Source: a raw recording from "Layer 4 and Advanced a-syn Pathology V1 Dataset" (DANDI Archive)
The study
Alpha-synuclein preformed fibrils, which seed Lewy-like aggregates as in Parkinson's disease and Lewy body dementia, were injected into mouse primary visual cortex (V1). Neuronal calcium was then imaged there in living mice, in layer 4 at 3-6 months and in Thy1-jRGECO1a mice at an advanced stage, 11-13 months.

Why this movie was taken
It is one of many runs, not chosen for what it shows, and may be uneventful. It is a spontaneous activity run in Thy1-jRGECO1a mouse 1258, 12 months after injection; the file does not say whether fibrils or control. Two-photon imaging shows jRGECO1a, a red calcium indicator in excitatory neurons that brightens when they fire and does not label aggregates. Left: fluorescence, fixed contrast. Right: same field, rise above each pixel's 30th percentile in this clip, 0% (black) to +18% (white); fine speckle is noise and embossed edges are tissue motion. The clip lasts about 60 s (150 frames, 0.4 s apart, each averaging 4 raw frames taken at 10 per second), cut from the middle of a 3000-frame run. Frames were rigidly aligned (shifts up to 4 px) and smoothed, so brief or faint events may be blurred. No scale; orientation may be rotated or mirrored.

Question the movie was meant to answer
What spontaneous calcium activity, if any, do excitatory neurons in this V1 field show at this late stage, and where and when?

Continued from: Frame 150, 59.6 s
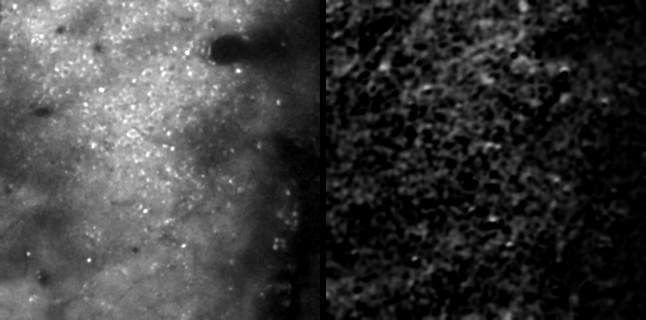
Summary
In V1, excitatory neurons admit calcium when they spike, jRGECO1a brightens, and the signal fades as pumps and exchangers clear it. Over this minute, the network alternated between sparse firing and three brief, probable population events. Sparse activity passed between individual soma-like bodies. One upper neuron lit in short bouts at 13.6-14.4, 16.4-16.8, 33.6-34.4 and 45.2-45.6 s, and one below the vessel at 43.6-44.8, 49.6, 54.0-56.4 and 57.6-58.8 s. A small group near the upper side margin lit at 21.6-22.8 s, a mid-field pair at 39.2-40.4 s and changing small sets at 42.8-46.8 s. Another upper spot, at 6.8-10.0 and 38.0-41.2 s, followed tissue movement and is not secure.

The events peaked near 10.8, 25.6 and 50.4-50.8 s. Allowing for blending between frames, the shared rise lasted roughly 0.4-0.8 s each time. Dendrites and axons brightened most in the lower field, scattered bodies rose by 25-50%, and the mesh then fell while bodies and lower neuropil outlasted it. Shared cortical drive could explain this. The mesh then lay about 5-8% below its usual level for 1-2 s, probably in part because background firing paused.

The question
The movie answers this in good part. Excitatory neurons are probably still spontaneously active at 12 months, both sparsely and in recurring groups. The frames at 11.2, 26.0 and 50.8 s show the group activity best: many of the same bodies are raised in the mid-field, at the upper side margin and below the vessel, with bright lower neuropil. Sparse firing is best supported at 13.6-14.0, 34.0, 39.2-40.4, 44.0 and 57.2-58.4 s. The frames at 0.0 and 59.6 s show little clear activity. Repeated axial displacement is an unlikely cause of the events, because resting puncta kept their contrast during them but lost some 12-17% during real movements near 7 and 38 s. One mouse with unstated treatment cannot show a fibril effect.

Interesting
1. Many of the same bodies reappear in the events: 24-29 of about 46 are shared between any two, where chance would give one or two, and 23 appear in all three. They probably form a recurrent ensemble; in awake mouse V1, stable ensembles can last weeks (PMC8376248). I am confident of the repeated layout, and fairly confident of the ensemble. Tracking these cells across sessions, with locomotion and pupil recording, would test its stability and what triggers it.

2. The mesh falls below its usual level after each event, recovering in about 1 s after the first and third and 2 s after the second. In the second and third dips resting puncta lose only 1-2% against 6-7% for the mesh, so loss of light or focus cannot be the main cause; the first is less clear. A network-wide pause resembling a down state is my best guess: neuropil calcium follows up and down states closely in anaesthetised mice (PMC9950142), but brain state here is not stated. Simultaneous field-potential recording and a calcium-independent label would decide.

3. Several bright resting puncta do not join the events. Unresponsive jRGECO1a collects in lysosomes in mouse V1 (PMC4846379) and in Thy1-jRGECO1a lines (PMC6181368), so that is the likeliest identity, with lipofuscin possible at this age. Inertness is fairly likely, identity a guess here. Spectral imaging, unlabelled littermates and LAMP1 staining would test it, with phospho-synuclein staining to check any link to pathology.

